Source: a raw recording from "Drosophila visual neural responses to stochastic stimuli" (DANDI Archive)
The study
The authors image neurons of the motion-detection circuit in the optic lobe of living fruit flies during visual stimulation. They manipulate single cell types, including by changing ion channel expression, to ask how input timing sets the speed tuning of direction-selective T4 (light edges) and T5 (dark edges) cells.

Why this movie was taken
It is one of many recordings, from a female labelled T4T5_GC6f_TNT, apparently a genetic control with the tetanus toxin transgene but no target cell type. T4 and T5 express GCaMP6f, brighter when calcium rises; two-photon excitation 930 nm. Left: fluorescence, fixed contrast. Right: dF/F against each pixel's 25th percentile in this clip, black -100%, white about +537%, dim pixels damped. The clip is the first 59.69 s of a longer session (raw frames 1-780 of 12762), 4 averaged per frame, about 0.3 s apart if the stated 13 Hz is right (the series header says 3 Hz). Scale and stimulus times are not recorded. Stored frames seem already motion-corrected; 183 raw frames shifted by over 8 px were moved back, so black margins and jumps are processing effects. Horizontal stripes or uniform flicker are probably stray stimulus light. It was not chosen for its content and may be uneventful.

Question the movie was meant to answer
How does T4/T5 calcium behave during visual stimulation in this control, as a comparison for flies with manipulated cell types?

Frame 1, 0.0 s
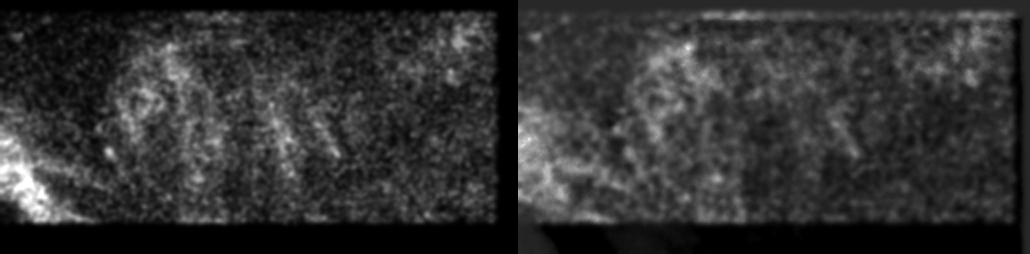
T4 and T5 neurons are the fly's first strongly direction-selective motion cells. From other work, T4 dendrites in the innermost medulla compare delayed and fast inputs about light edges, and T5 dendrites in the first lobula layer do the same for dark edges. Both send axons into four lobula plate layers, each preferring one direction of motion. Excitation opens calcium channels, and GCaMP6f brightens as calcium enters, reporting activity with a lag of a few hundred milliseconds. Tetanus toxin would block transmitter release by cleaving synaptobrevin, but with apparently no target cell type, the input circuit should work normally, giving the reference response.

At the start, calcium signal is low across most of the labelled tissue. A faint arc of neuropil and several thin, oblique strands barely rise above photon noise, and may be layers of processes or neurite bundles. The strongest signal comes from a dense mass at one corner, with small dark gaps and fine processes extending from it. It could be packed terminals or cell bodies whose nuclei exclude GCaMP; this view does not settle which. That mass and the arc also sit somewhat above their own dF/F baselines, suggesting modest activity, though residual brain movement could do the same in one frame. Whether a stimulus is on is unknown.

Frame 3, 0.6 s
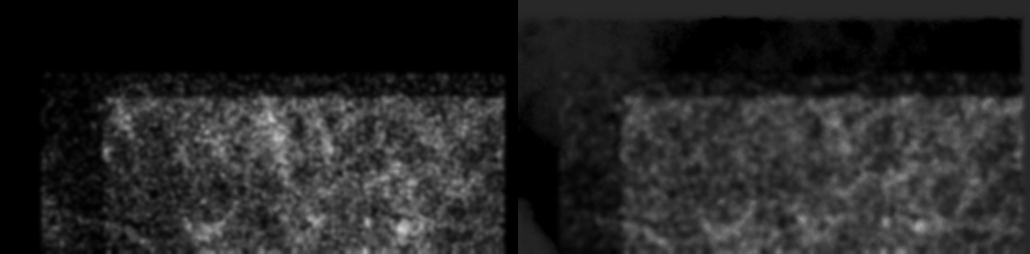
The brain itself moves over this interval, which limits what can be said about T4/T5 activity. Around 0.3 s, a patch of labelled processes at the corner opposite the dense mass brightens about 1.8-fold within one averaged frame, in raw fluorescence as well as dF/F. A calcium influx could rise that fast, as GCaMP6f responds within a few hundred milliseconds. However, the arc and strands also change shape then, so tissue shifting into the focal plane is at least as likely.

By 0.6 s the imaged field has been displaced far enough that the patch and dense mass lie outside it; their disappearance is not a calcium decay. The central strands stay roughly aligned without a clear rise, while a curved process and a bright spot appear in tissue newly brought into view. The fly probably contracted its head, proboscis or body muscles, common causes of brain motion in other live-fly recordings. No stimulus-locked response can be identified.

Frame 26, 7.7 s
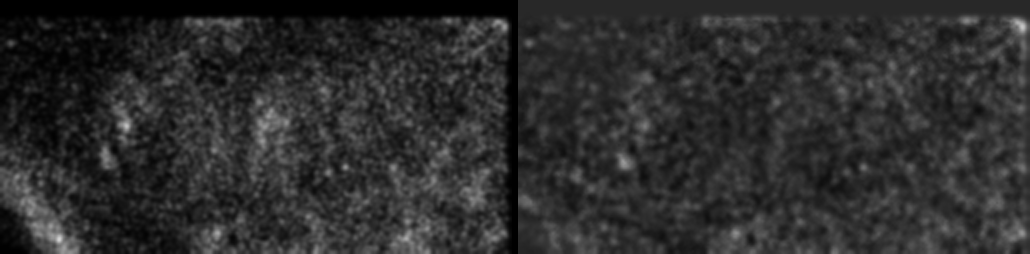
The brain stays displaced for most of this interval, then returns near its starting position by 7.7 s. Labelled tissue is visible again at the corner where the dense mass lay, supporting the earlier view that its loss was displacement, not calcium decay.

While displaced, several separate clusters of T4/T5 processes are bright at 1.8 s. They change in shape and relative strength through 5.2 s and have largely faded by 6.5 s, before the brain returns. A compact spot on the other side stays bright through 5.2 s, then weakens. These unequal time courses could reflect local calcium entry, probably in groups of terminals or dendrites. GCaMP6f usually decays within about a second, so seconds of brightness would need repeated input. However, axial drift or tilt could carry different processes through focus and look the same.

By 7.7 s dF/F is low almost everywhere, so no sustained, field-wide activation is evident.

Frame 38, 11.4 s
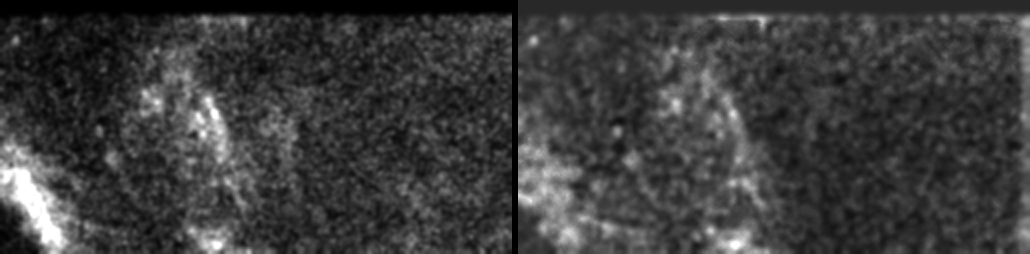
The T4/T5 neurons begin what is probably a visual response at the end of this interval, after earlier brightenings that are harder to assign. From about 8 s the dim background outside the labelled tissue slowly rises, as it does in other recordings of this dataset, so stray light probably reports a brightening screen. A process at the edge farthest from the corner mass is bright at 8.0–8.9 s; processes on that side also brighten then in some other control flies, so early calcium entry is plausible. A central tuft tapering into a thin neurite follows at 8.9–9.8 s, together with a fine process leaving the corner mass. Their joint appearance favours a shift in depth, and 10.8 s is quiet.

At 11.1 s the part of the arc nearer the corner mass, a cluster at the lower edge and the mass itself brighten. By 11.4 s a curved row farther out is lit and the mass passes the display limit. The brain holds its lateral position, and the two compact spots change little. Three other control flies show a wave of activation moving away from the mass at 11–14 s, so this is probably retinotopic recruitment by a moving bright edge, which drives T4. Some refocusing may add to it.

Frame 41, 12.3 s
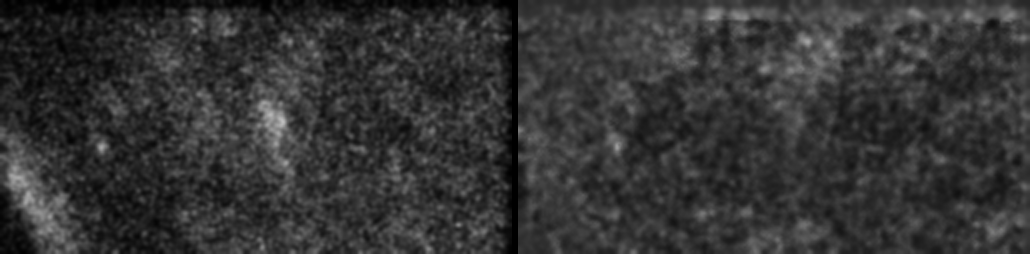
The activation at 11.4 s moves on across the T4/T5 processes and leaves the first ones quiet within about 0.9 s. The dense corner mass falls from past the display limit to a dim, diffuse band, while the curved row and the cluster below it are largely gone by 12.0 s. GCaMP6f can clear this fast once calcium is pumped out of the neurites, so the decline fits a brief T4/T5 response.

The next tissue out takes over as the row fades: the central patch strengthens in raw fluorescence at 12.0 s, and by 12.3 s dF/F has risen beside its upper end, farther from the mass. This order agrees with the outward wave that three other control flies show at these times, as expected if an edge sweeps across neighbouring retinotopic columns. In the other controls where a similar band is in view, it also brightens briefly at about 12 s. Much of the central patch stays near its dF/F baseline, so part of its return could still be a recovery of depth.

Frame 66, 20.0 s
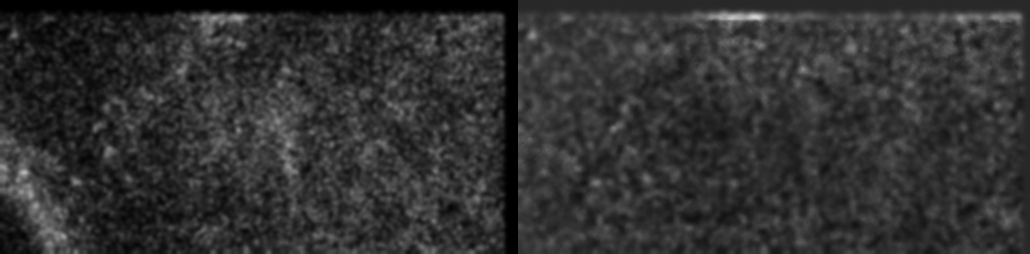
The outward wave reaches its end and the T4/T5 neurons then stay near resting calcium for more than six seconds. At 12.6 s dF/F is clearest beyond the central patch, farther from the corner mass than at 12.3 s, and by 13.5 s it is gone. Background light outside the tissue then stays high and steady, as in other recordings of this dataset, so the screen was probably bright with no edge crossing it. T4 and T5 need a moving edge, which would explain the lull; other control flies show no wave in this period either.

GCaMP6f is dim at low calcium, so much of the neuropil barely clears photon noise. The central patch waxes and wanes in raw fluorescence, clearer at 13.5 and 18.8 s than at 17.5 or 20.0 s, while its dF/F stays near baseline, so small axial drift is more likely than firing.

The two compact spots beside the corner mass are the main exception. Both are elevated at 13.5 s, the lower one at 14.8 and 16.0 s, the upper at 18.8 s, and neither clearly at 20.0 s. They could be varicosities with brief local calcium entry, but structures this small also dim with slight defocus. The bright dF/F strip is at the motion-corrected margin.

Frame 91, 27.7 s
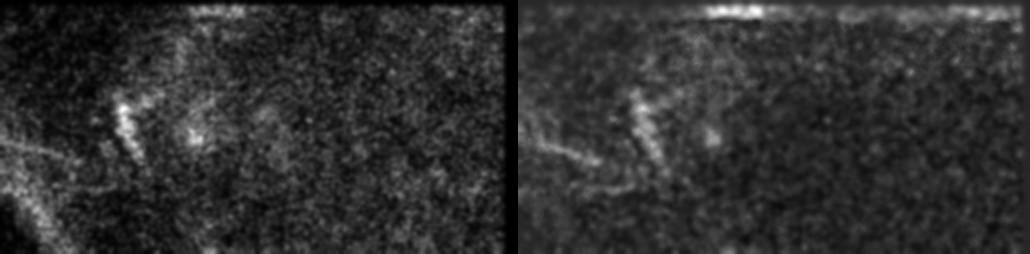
A second wave of activation crosses the T4/T5 processes, again away from the corner mass. The neurites are at baseline at 22.8 s. At 23.1 s an oblique chain of beaded processes beside the compact spots lights up within 0.3 s. The arc follows at 23.4–23.7 s, then the central patch and a spot beyond it at 24.0–24.6 s, with weaker dF/F rises persisting to about 25.8 s. The brain keeps its lateral position, and the corner mass stays near its dF/F baseline. Three other control flies show a wave in the same direction at 23.5–26.5 s. Background light outside the tissue falls from about 21 s, in those flies too, so the stimulus was probably a moving dark edge, which drives T5. The silence of the mass would fit a region dominated by T4.

By 27.7 s a beaded row of processes, a compact spot beside it and a thin neurite from the corner mass stand out together, while the central patch dims. Calcium entering a few neurites could do this within the time since 26.5 s. However, the other recordings show no wave then and similar thin processes emerged around 9.5 s, so the brain has probably returned to a similar depth.

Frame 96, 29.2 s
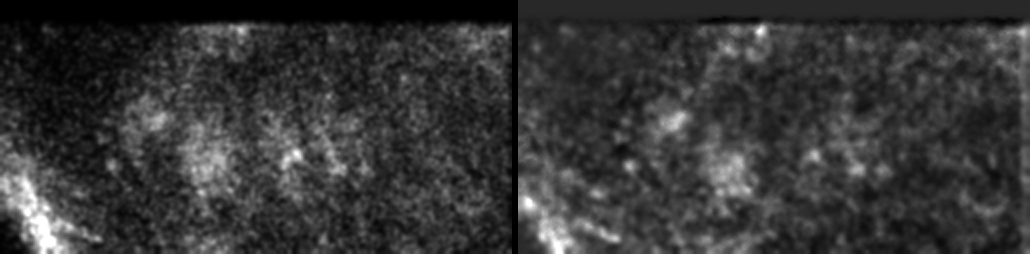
The T4/T5 processes light up one after another, most simply because the brain is still sliding through the focal plane. The beaded row peaks at 28.0 s with a side branch at its upper end, then fades and is gone by about 28.9 s. Beside it, the compact spot gives way to a tuft narrowing into a neurite, clearest at 28.6 s and only a diffuse patch by 29.2 s. That change of shape looks like successive optical sections through an arbor, which calcium decay alone would not produce. Two clusters farther from the corner mass emerge at 28.9 s as the mass itself brightens, and the field shifts visibly by 29.2 s.

The order, row, then tuft, then farther clusters, resembles recruitment of a retinotopic array. However, other recordings of this dataset show no wave at this time, and their background light is low and steady, as if the screen were dark and unchanging. A shared moving edge is therefore unlikely. The row's jump within 0.3 s is fast enough for calcium entry, so activity tied to the movement or arising spontaneously may be superimposed.

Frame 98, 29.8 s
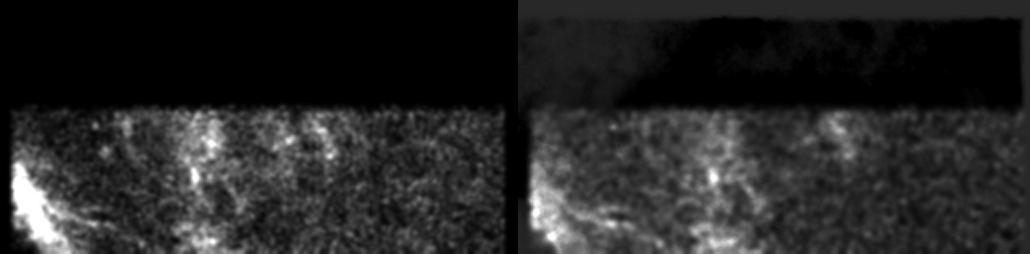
The fly's brain makes another abrupt movement, large enough by 29.8 s to carry part of the arc out of the imaged field. The missing tissue, including the black dF/F region, is absent data, not a fall in calcium.

The T4/T5 processes that remain stay bright across the jump. The central patch and the tuft beside it sharpen by 29.5 s and keep their relative positions at 29.8 s, when a compact spot stands out on a thin process below the patch. A further cluster beyond it strengthens from 29.5 s. Calcium may be elevated in some of these processes, since several exceed their dF/F baselines.

The neurite leaving the corner mass argues for focus change, however: it is distinct at 29.2 s, almost lost at 29.5 s, then longer and apparently branched at 29.8 s. Calcium clearance and re-entry would be unlikely to do this so quickly. Probably the same movement, sliding the brain in depth since about 27.7 s, has now become strongly lateral.

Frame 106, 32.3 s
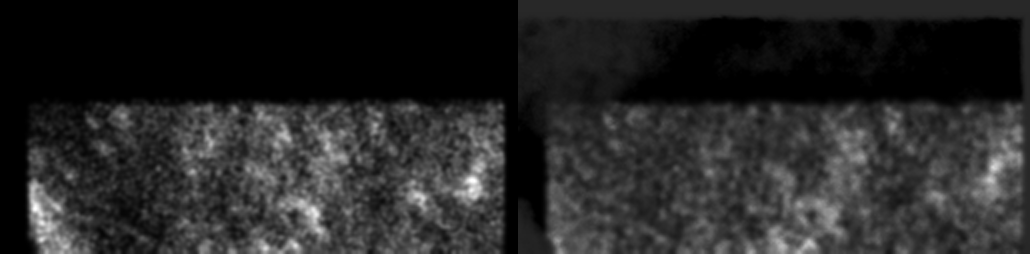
The brain stays displaced, and brightness passes to T4/T5 processes progressively farther from the corner mass. The central tuft is strong at 30.2 s, a branching row beyond it appears at 31.1 s, and clusters farther out emerge at 32.0 s and brighten by 32.3 s. A tilting brain could bring successive regions into focus, or neighbouring retinotopic columns could be recruited in turn. Other control flies show no outward wave at 30–32 s while their screen light is low, so tilt is the better explanation for the tuft and row. The farthest clusters are less certain, because in those flies the next response starts on that side at about 33 s.

The row rises within about 0.3 s, in dF/F too, while the tuft, the corner neurite and the compact spots change much less, so local calcium entry remains possible. Depth has not held steady, though: the tuft regains its narrow stem at 31.4 s, then by 32.3 s is diffuse as the neurite almost vanishes and the row breaks into a curved cluster. The mass's drop after 30.2 s is partly tissue leaving the field, not necessarily calcium decay.

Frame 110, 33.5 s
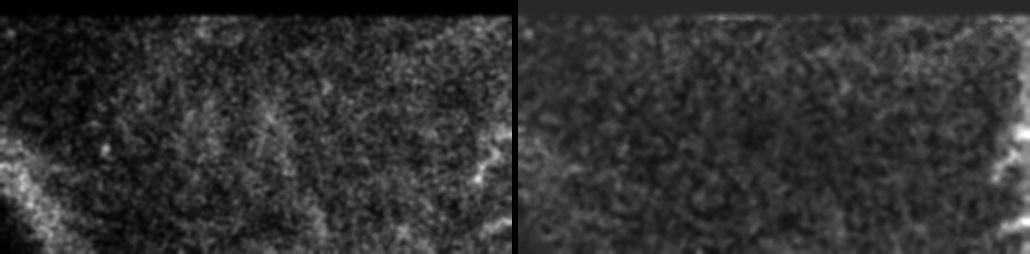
The fly's brain swings back to its usual position by 33.5 s, and the central T4/T5 processes lose their brightness just before it does. The curved cluster breaks up at 32.6 s and is nearly gone by 32.9 s, with the field still displaced. GCaMP6f could decay that fast once calcium entry stops, but a compact spot near the corner mass sharpens at 32.6 s as an oblique process emerges at the opposite edge by 32.9 s, so focal depth was probably changing too. Fading before lateral return also occurred around 6.5 to 7.7 s, which suggests a repeated movement with depth recovering first.

At 33.5 s the corner mass is visible again as a band near its dF/F baseline, and the central patch is faint in both measures, so no widespread calcium rise outlasts the movement. The curved processes at the far edge are the exception. They are bright in raw fluorescence too, so the unreliable dF/F at the outermost margin does not explain them. In three other control flies a response starts at this edge at about 33 s, as stray light rises, so these may be the first neurons reached by a new bright edge.

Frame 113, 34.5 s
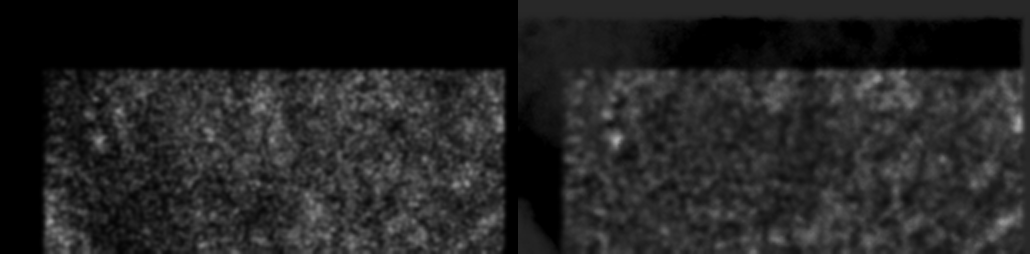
The fly moves its brain again after less than a second near its usual position, and most T4/T5 neurites stay near resting calcium as it does. The jump falls within the 34.2 s average, where a partly sampled strip looks dim. By 34.5 s most of the corner mass lies outside the field, so its loss is not calcium clearance.

Unlike the displacements around 1.8 and 30 s, this one has not yet lit up the central processes: the patch stays faint, with only weak, diffuse dF/F rises. Lateral movement alone therefore does not produce those bright clusters; they need a further depth change, real calcium entry, or both.

Beside the corner mass, one compact spot becomes several by 33.8 s, smears at 34.2 s, and one is elevated again at 34.5 s. These could be varicosities with local calcium entry, but small neurites crossing focus is likelier. The far-edge processes weaken by 34.2 s, and one reappears faintly. Their activity, if real, is therefore brief, as it would be if an edge had passed the columns they serve.

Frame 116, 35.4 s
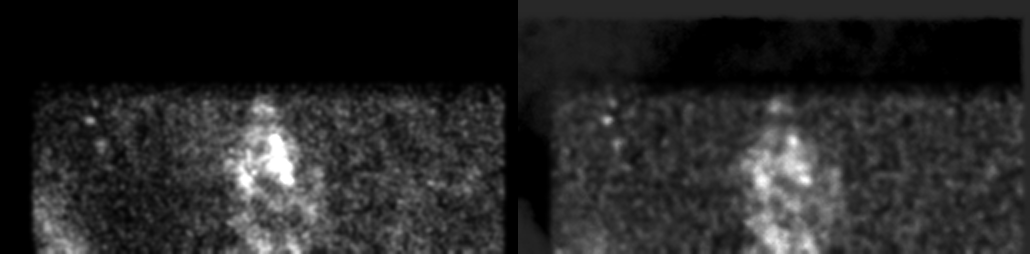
A wave of activation now runs through the central T4/T5 processes toward the corner mass, even though the brain is displaced. A small cluster appears first, at 34.8 s. By 35.1 s a beaded process on its mass-facing side is bright, and by 35.4 s that process is broader, with a second group lit still nearer the mass and more processes at the lower edge of the tissue in view. dF/F rises in all of them, and the beaded process keeps its position while strengthening, as expected if calcium builds up in the same neurites.

Three other control flies show a wave toward the mass at 33–36 s, while stray light rises from about 32 s. The likeliest cause is therefore a bright edge moving opposite to the earlier ones and recruiting T4 cells column by column; the wave here passes within about a second of theirs. The corner mass re-enters near its dF/F baseline and the compact spots do not brighten in parallel, so the activation is local. Depth change may still contribute, since the first cluster becomes diffuse as its neighbours emerge.

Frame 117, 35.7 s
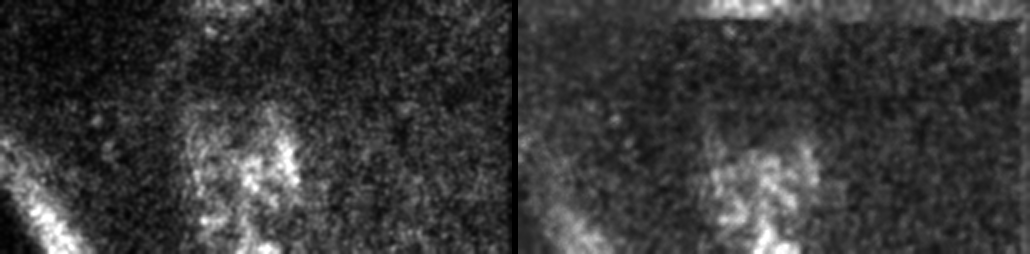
The fly's brain returns laterally to about its usual position while the wave through the T4/T5 processes continues toward the corner mass. Before the returns near 7.7 and 33.5 s the central processes had already faded, so depth recovering first is not a fixed rule of these movements. Persistence in raw fluorescence and dF/F fits a response still in progress plus calcium not yet cleared, since GCaMP6f typically takes several hundred milliseconds to decay.

The broad process that dominated at 35.4 s thins into a narrow branch within a looser mesh, while processes at the lower edge and nearer the mass become the brightest. Uniform decay would not redistribute signal this way; new calcium entry in the next columns would, and a focal change may add to it.

The corner mass now shows a bright core with fine processes, and its dF/F is well above that at 33.5 s. In two other control flies the corresponding band also brightens as a bright edge passes, so T4 activity here is plausible. The two compact spots dim slightly, arguing against a field-wide calcium rise.

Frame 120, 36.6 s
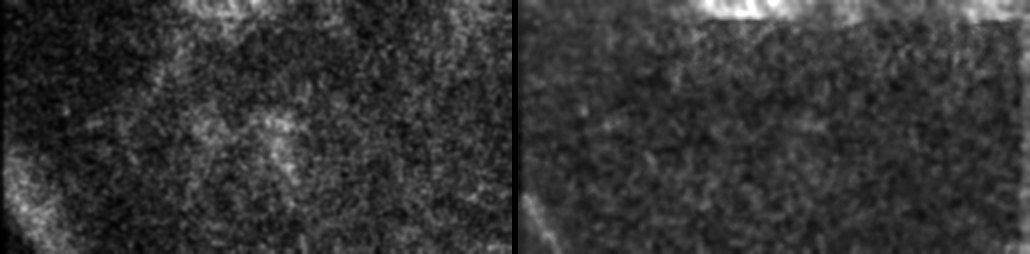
The wave through the T4/T5 processes finishes on the side nearer the corner mass, and the central neurites are back near resting calcium by 36.3 s. By 36.0 s most of the mesh has faded, while strands closest to the mass persist and stand out as a hooked process, which is then lost by 36.3 s. The earliest recruited neurites fade first and the last recruited fade last, as expected of a passing edge, and pumps clearing calcium after a brief input would let GCaMP6f fall this quickly. The hooked process also looks sharp, so a final optical section through an arbor leaving focus may contribute.

The corner mass brightens to a peak at 36.0 s and then declines, alongside the last of the wave. By 36.6 s the familiar central patch has re-emerged in raw fluorescence with dF/F near baseline, so the brain has probably recovered its usual depth.

The fly's brain is still shifting laterally: the corner mass slides outward, which explains the thin dF/F rim at its outer border without calcium entry.

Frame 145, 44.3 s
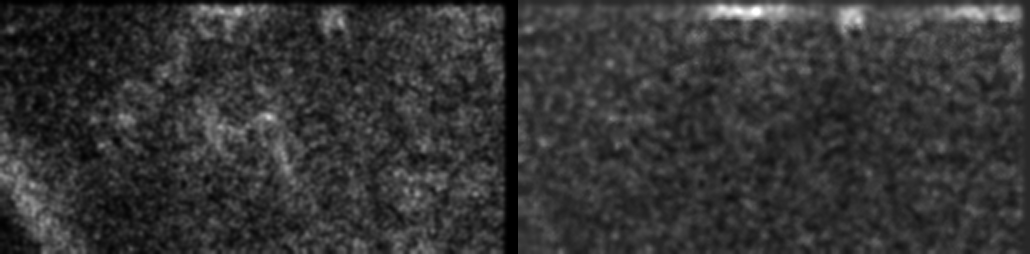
The T4/T5 neurons settle back near resting calcium for nearly eight seconds, with the brain held close to its usual lateral position. The corner mass falls back toward its dF/F baseline within about a second, so the preceding burst leaves no lasting, widespread activation. Background light stays high and steady, as between the earlier waves, so probably no edge is moving.

The central patch is the main exception. Its upper end brightens at 39.1 s with a small local dF/F rise, fades by 40.6 s and is barely distinct at 41.8 s. At 42.8 s a sharp, branching process flares there, with raw fluorescence nearly doubling within 0.3–0.6 s and a clear dF/F rise; it weakens at 43.1 s and is near baseline by 43.4 s, leaving a thin process at 44.3 s. This rise and decay fit a brief calcium transient in a few neurites. Other control flies show no matching wave at this time, so it would be spontaneous, and the changing outline leaves axial drift possible.

The compact spots beside the mass come and go separately, the upper one elevated at 40.6 and 43.1 s, so they do not report a shared response. The new bright cluster at 44.3 s lies at the unreliable margin.

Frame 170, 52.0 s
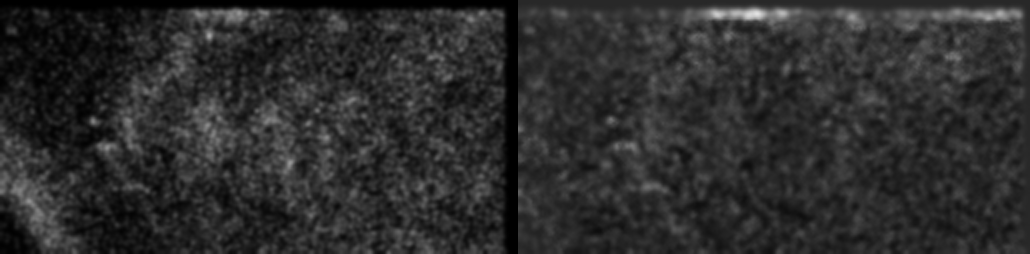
A wave of activation runs through the T4/T5 processes toward the corner mass, this time with the brain held near its usual lateral position. At 45.5 s the central neurites are near baseline. A faint rise farther out at 46.5 s is followed at 46.8 s by a looped process, at 47.1 s by a cluster of bright spots nearer the mass, and at 47.4 s by a compact group in the lower central patch, whose dF/F peaks above 400%. The front then passes to strands nearer the mass at 47.7–48.0 s and is largely gone by 48.6 s. Each group stays bright for only a few tenths of a second, so GCaMP6f rises and decays as its neighbour is recruited.

Three other control flies show a wave in the same direction at 45.5–48.5 s, while background light falls, here as there. A moving dark edge recruiting T5 cells in retinotopic order is therefore the likeliest cause. The corner mass stays near its dF/F baseline, arguing against a general refocus.

Later changes are weaker: a diffuse band at 49.5 s, fine processes across a wider area at 50.8 s, and slightly elevated thin processes near the corner mass at 52.0 s. Their changing shapes favour drift.

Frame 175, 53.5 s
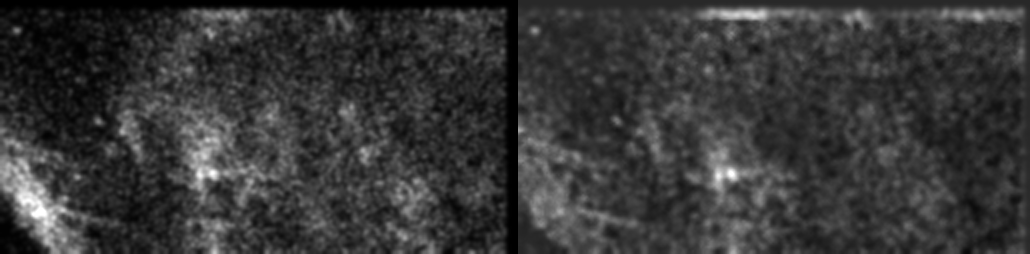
The T4/T5 processes at the lower end of the central patch brighten and stay bright for about a second with the brain near its usual lateral position, probably because its depth has changed again. The patch rises within 0.3 s of the quiet moment, in dF/F too. By 52.6 s its signal narrows to a branch point, which becomes an oblique process at 52.9 s and two compact spots by 53.5 s. The set of lit structures closely resembles that seen around 30 s, when the brain was displaced. Other control flies show no wave at this time, and background light is low and steady, so a moving edge is unlikely. Repeated local calcium entry remains possible, as GCaMP6f would need it to stay bright this long.

The corner mass rises over the same period, with dF/F reaching about 100%, and a thin neurite leaving it lengthens by 52.9 s. Another process emerges from its upper side by 53.2 s. These emerging shapes also favour a shift in depth. The compact spots beside the mass do not follow the same course, arguing against a field-wide calcium rise. A looped cluster farther away peaks at 53.2 s and is already weaker by 53.5 s.

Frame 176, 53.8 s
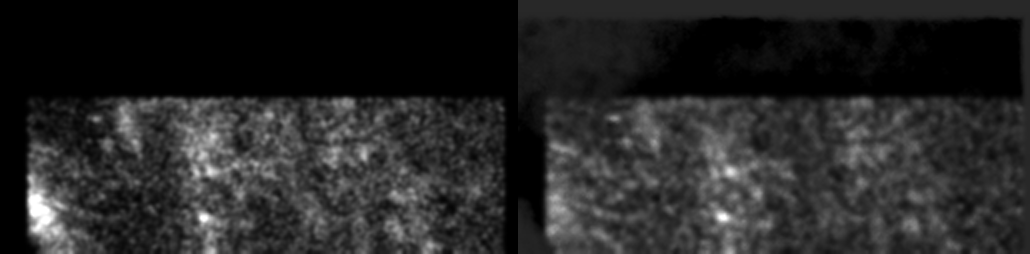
The fly's brain jumps sideways again, ending some 18 seconds of relatively stable lateral position. The arc and the outer part of the corner mass now lie outside the imaged field, so their loss is absent data, not calcium clearance.

The central T4/T5 processes stay moderately bright across the jump. The paired spots at the lower end of the patch weaken to about one, while another stands out farther down the same line of processes, in dF/F too. Calcium could be decaying in one neurite and entering the next, since 0.3 s is enough for GCaMP6f to rise, but a depth shift during the jump could exchange them just as easily.

The neurite leaving the corner mass becomes shorter and more diffuse while the mass's remaining core brightens in raw fluorescence and dF/F. These opposite changes favour refocusing over shared activation. The upper compact spot and its neighbouring tuft keep their positions and change little, so there is no field-wide calcium rise.

